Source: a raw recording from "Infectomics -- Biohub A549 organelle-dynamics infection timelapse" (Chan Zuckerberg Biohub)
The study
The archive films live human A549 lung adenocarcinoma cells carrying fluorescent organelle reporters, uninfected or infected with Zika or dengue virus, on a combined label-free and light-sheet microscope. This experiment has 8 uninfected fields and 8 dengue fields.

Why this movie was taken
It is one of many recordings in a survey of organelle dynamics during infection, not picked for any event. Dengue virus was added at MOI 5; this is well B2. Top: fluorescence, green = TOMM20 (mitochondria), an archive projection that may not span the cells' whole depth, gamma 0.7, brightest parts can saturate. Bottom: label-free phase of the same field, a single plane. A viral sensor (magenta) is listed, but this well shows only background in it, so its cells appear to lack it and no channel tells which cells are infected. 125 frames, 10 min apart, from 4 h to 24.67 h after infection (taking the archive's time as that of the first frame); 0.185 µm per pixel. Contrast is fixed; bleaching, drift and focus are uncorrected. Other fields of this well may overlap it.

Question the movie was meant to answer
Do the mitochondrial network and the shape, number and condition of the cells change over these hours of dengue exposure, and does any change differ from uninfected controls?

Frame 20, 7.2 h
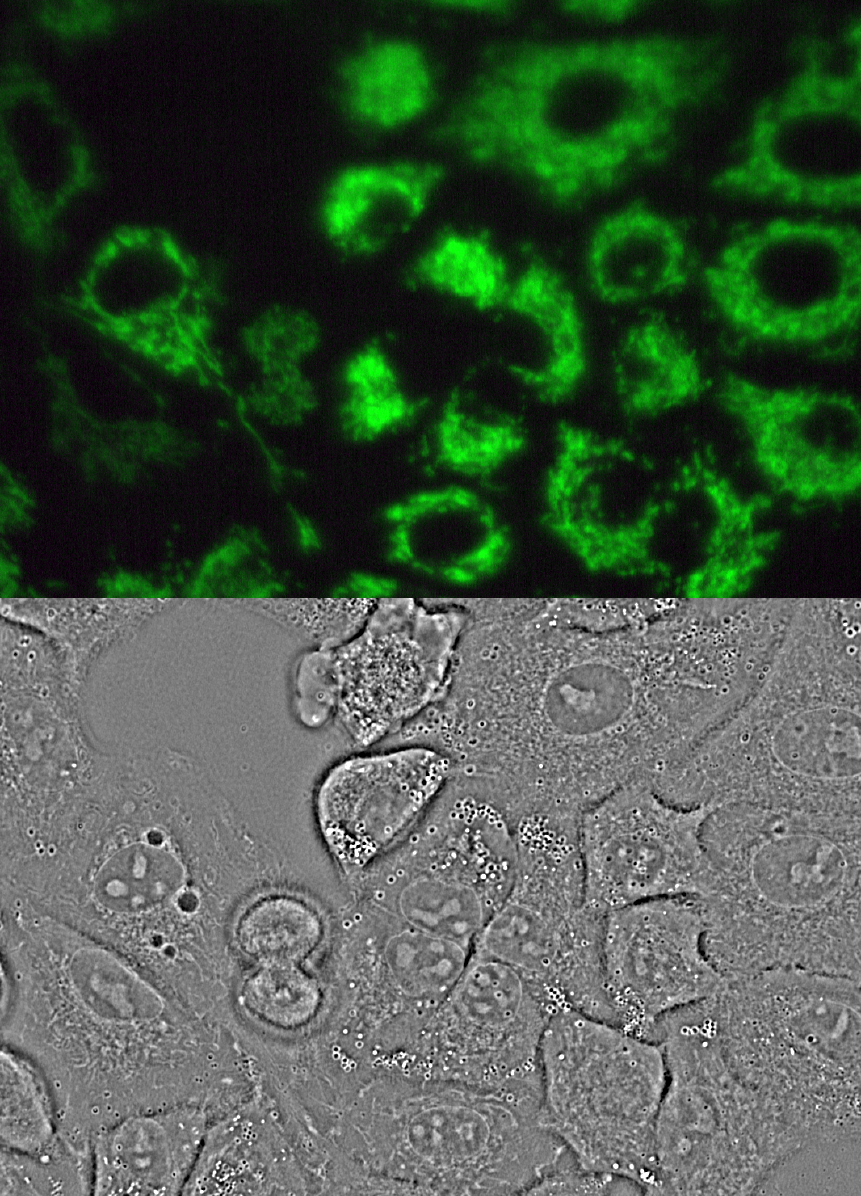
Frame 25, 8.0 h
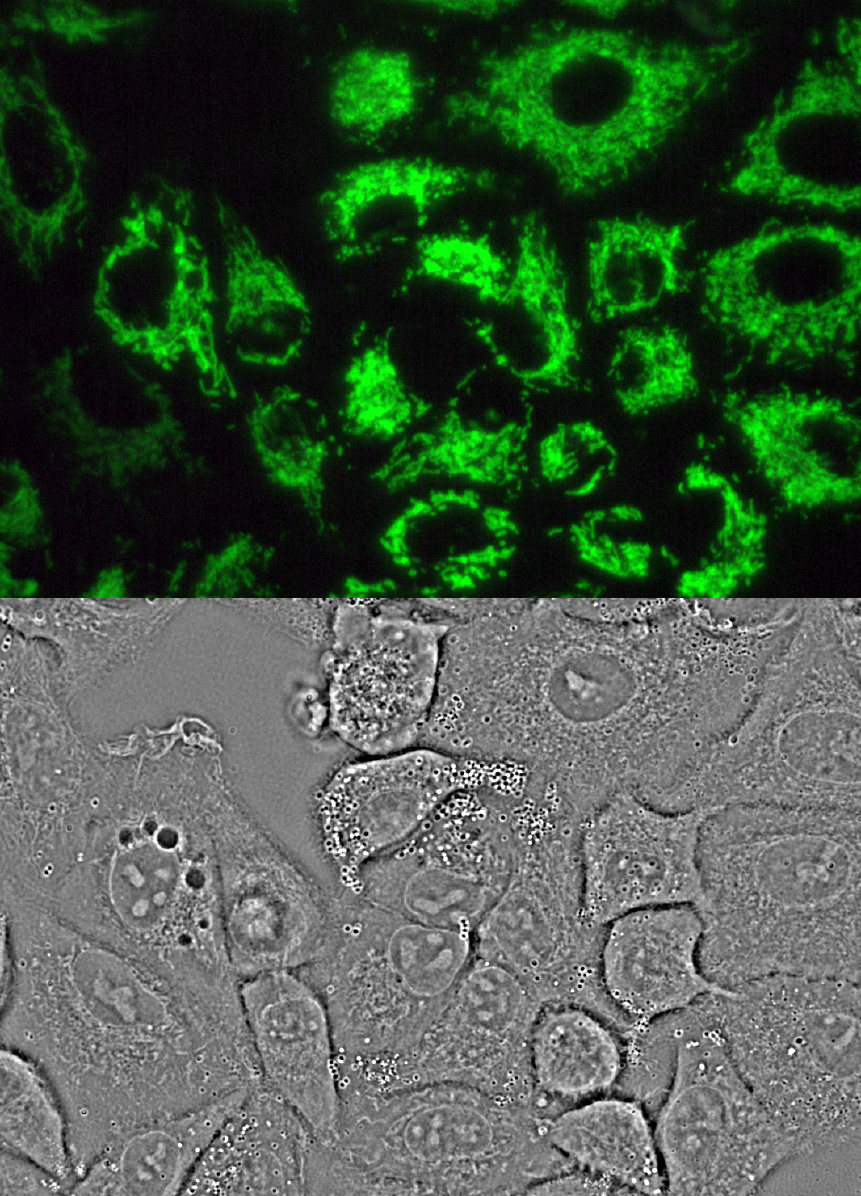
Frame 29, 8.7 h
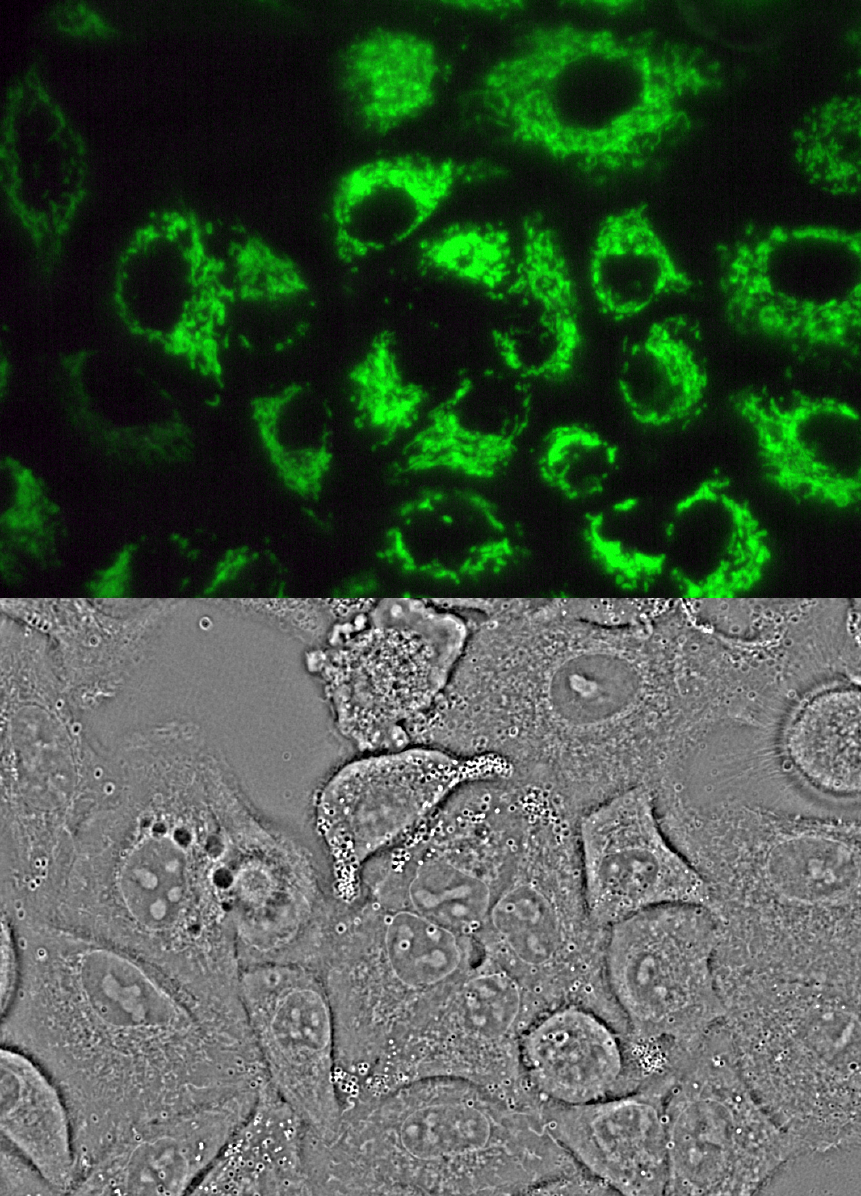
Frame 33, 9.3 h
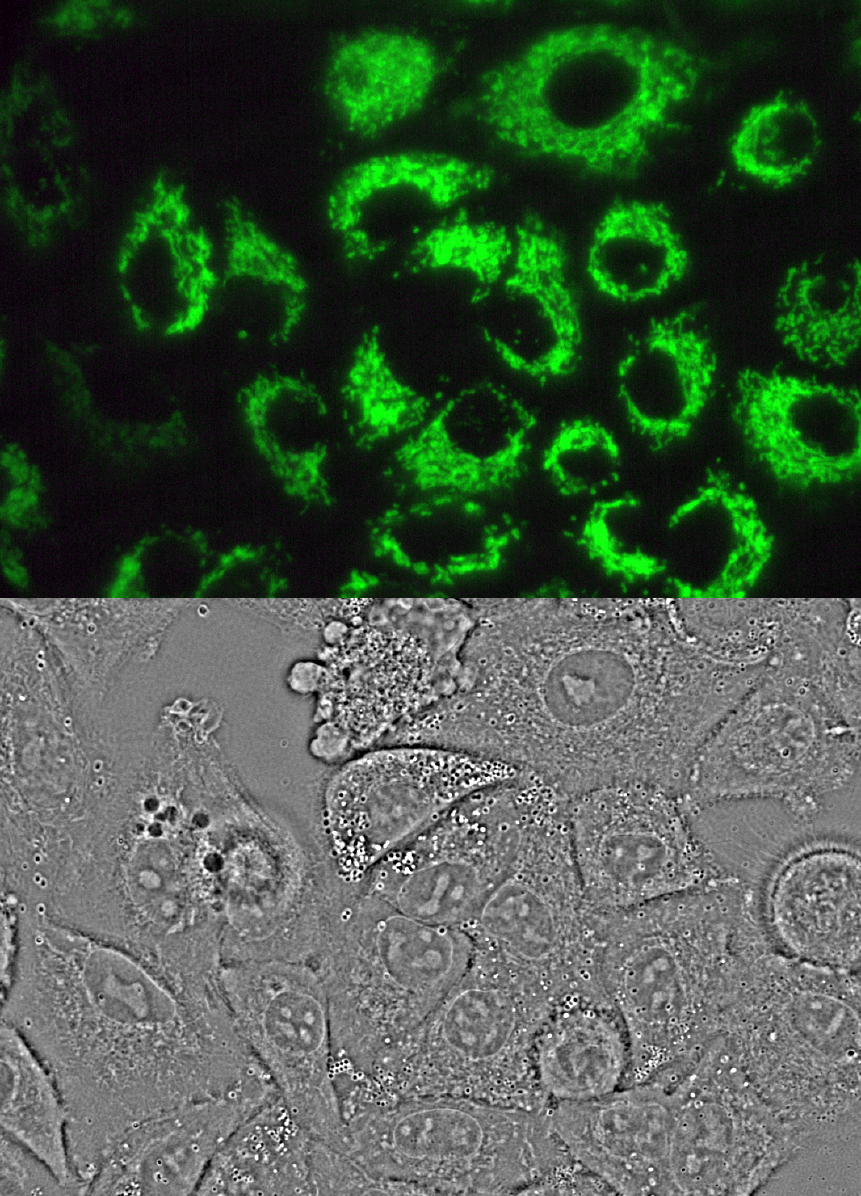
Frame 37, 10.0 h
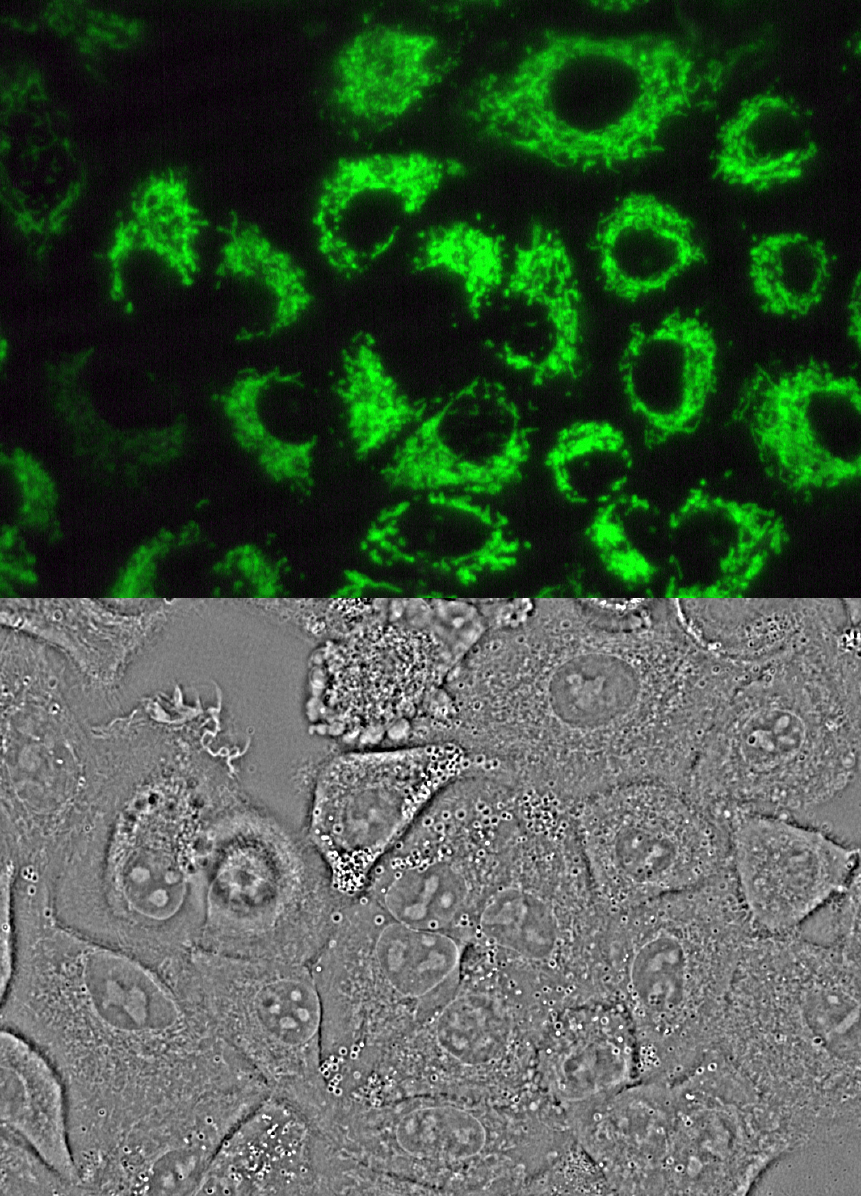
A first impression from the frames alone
Two sister cells collapse within about 10-20 minutes of each other, nearly 14 h after birth. Seen: the two cells that collapse at 20.8-21.2 h, which the notes call only 'two flat neighbours', can be followed back through the sheets to the two daughters of the 7.2 h division. The lower daughter stays in nearly the same place from 8 h to 20.5 h. Both are spread with visible mitochondrial networks until just before they fail together, and only one carries the ringed body, so that body is not a sufficient explanation. Known: sisters treated with apoptosis inducers can share death timing because they inherit similar levels of death-pathway proteins, and this fades as they diverge. Inference: a shared inherited state, perhaps viral load or a death-threshold protein, timed both deaths. A signal passed between touching cells or a local insult could do the same. This is one pair, so coincidence is possible.

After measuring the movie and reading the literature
Two sister cells collapse within ten minutes
In one dengue-exposed culture, two sister cells looked healthy for 14 hours and then both collapsed within the same ten minutes, but this happened in only 1 of 5 sister pairs traced, so a shared inherited timer is not shown.

What could not be tested comes first. No channel reports infection in this well, there is no caspase reporter, and only five sister pairs were informative, so no cause can be assigned. The count also runs against a precise inherited timer: 1 of 5 pairs collapsed together.

The event itself is real. A spindle-shaped A549 cell divides at 7.2 h (frame 20). Both daughters spread and can be followed to frame 102, where both are flat with mitochondrial networks. One frame later both are collapsing: the lower fully blebbed, the upper still retracting, so the lower probably leads by minutes. Phase contrast in the lower cell jumps from 33 to 64 at frame 103; the upper goes 39, 44, 65 over frames 102-104; left and right neighbours do not change. A box beside the upper cell also rises, 38 to 46, but the cell there stays spread. The interval is at most about 10 min, at 13.8 h of age.

Imaging could not readily have produced this: shift is about a pixel, no frames repeat, and the collapse appears in both channels. The phase is a single plane and the fluorescence a projection that may miss depth, so the order of collapse, the nature of the ringed body and subtle mitochondrial change are uncertain. The 10-min sampling limits the rest.

The other four pairs differ. In the main movie one pair is discordant by at least 7.5 h, and one loses a sister at frame 121 with too little film left to judge. In B2_001001 two pairs lose both sisters, 2.5 h and 3.0 h apart. A loose correlation is possible but untested.

Rough chance figures (assumed cell and neighbour numbers) are 2% for one exact match among five sister pairs, 6% within one frame, 22% for some touching pair in one frame across three fields and 52% within one frame. Near-synchrony also occurs without known kinship, at frames 63 and 65 in B2_001000 and 78 and 80 here. Contact is a third possibility: cells touching a collapsing cell contracted in the same frame in B2_001000, though they lived, while neighbours elsewhere did not react. These sisters touch, so kinship and contact are confounded.

Correlated sister death is known in drug-treated cells: near-synchronous soon after division and about 0.5 later, r = 0.54 under vincristine, shared modality in A549 under a toxin. I found no dengue report. What is new is one well-documented example, cause undecided.

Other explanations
1) Inherited state or shared viral load (25%). For: same birth, same interval; drug precedents. Against: 13.8 h is late for tight synchrony by those precedents; 4 of 5 pairs not synchronous. Pairs (c) and (d), 2.5-3 h apart, could fit a loose correlation; not tested.
2) Contact, traction or a signal (25%). For: the cells touch and the lower seems to lead; in B2_001000 cells touching a collapsing cell contract and bleb in the same frame (63), though they survive. Against: the lower cell's left and right neighbours do not react, and touching neighbours of the frame-80 and frame-121 deaths stay intact. In this pair kinship and contact cannot be separated.
3) Coincidence (50%). For: a check figures; two cells not known to be sisters collapse 2 frames apart in B2_001000 (63, 65), and two of different lineage in the main movie (78, 80). Against: the sister-specific chance is only about 2%.
4) Local insult or field-wide shock (small, inside the rounding above): no focus or drift jump; I saw no other blebbing collapse in the frames checked (13, 20). A rounded cell near (620,550) vacuolates gradually from frame 102, about 380 px away, probably incidental but close in time.
5) Persisting cytoplasmic bridge: not seen after spreading, not excluded; inside rival 2.
6) Tracking error (<3%) or imaging artefact (<2%): checks.

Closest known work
Nearest opened: PMC4207462 (passages), a model of TRAIL-induced death that restates Spencer et al.: recently divided HeLa sisters die almost synchronously (correlation near 1), about 0.5 for older sisters. Same: sister death timing and its decay. Differs: drug plus cycloheximide, HeLa, hundreds of cells. The Spencer paper itself could not be opened.
PMC6303304 (opened, passages): sister time-to-death r = 0.54 under vincristine, 0.05 for unrelated cells in a synchronised population. Same: time-lapse tracking of sisters at 10 min. Differs: leukaemia suspension cells, drug, death scored by a dye.
PMC6039982 (opened, passages): A549 pedigrees under yessotoxin; sisters tend to share death modality and tree size. Same cell line; differs in toxin and in emphasis on modality.
PMC8590049 (abstract only): stressed cells protect neighbours, opposite in sign to contact death.
PMC9640912, PMC5826272 (abstract openings only): live dengue reporter; strong cell-to-cell heterogeneity in virus abundance. Nothing on sister death timing in what I read.
Left as new: only one dengue-exposed example; no new rule. No direct match found for virus-induced sister death, on a limited open-access search.

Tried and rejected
An automatic phase-texture step detector found the focal event but also flagged mitoses, debris and edges (84-115 hits in each B2 movie; printed output was cut off), so it served as a guide only and deaths were listed by eye. A pre-collapse TOMM20 warning was looked for: none in the lower cell; the upper fell more than the field but less than a survivor. A third death at frame 103 suggested by the detector proved to be gradual vacuolation. Not done: dense tracking beyond B2_001001's left half and B2_001000's centre; a sister versus age-matched non-sister test; a quantified control death rate.

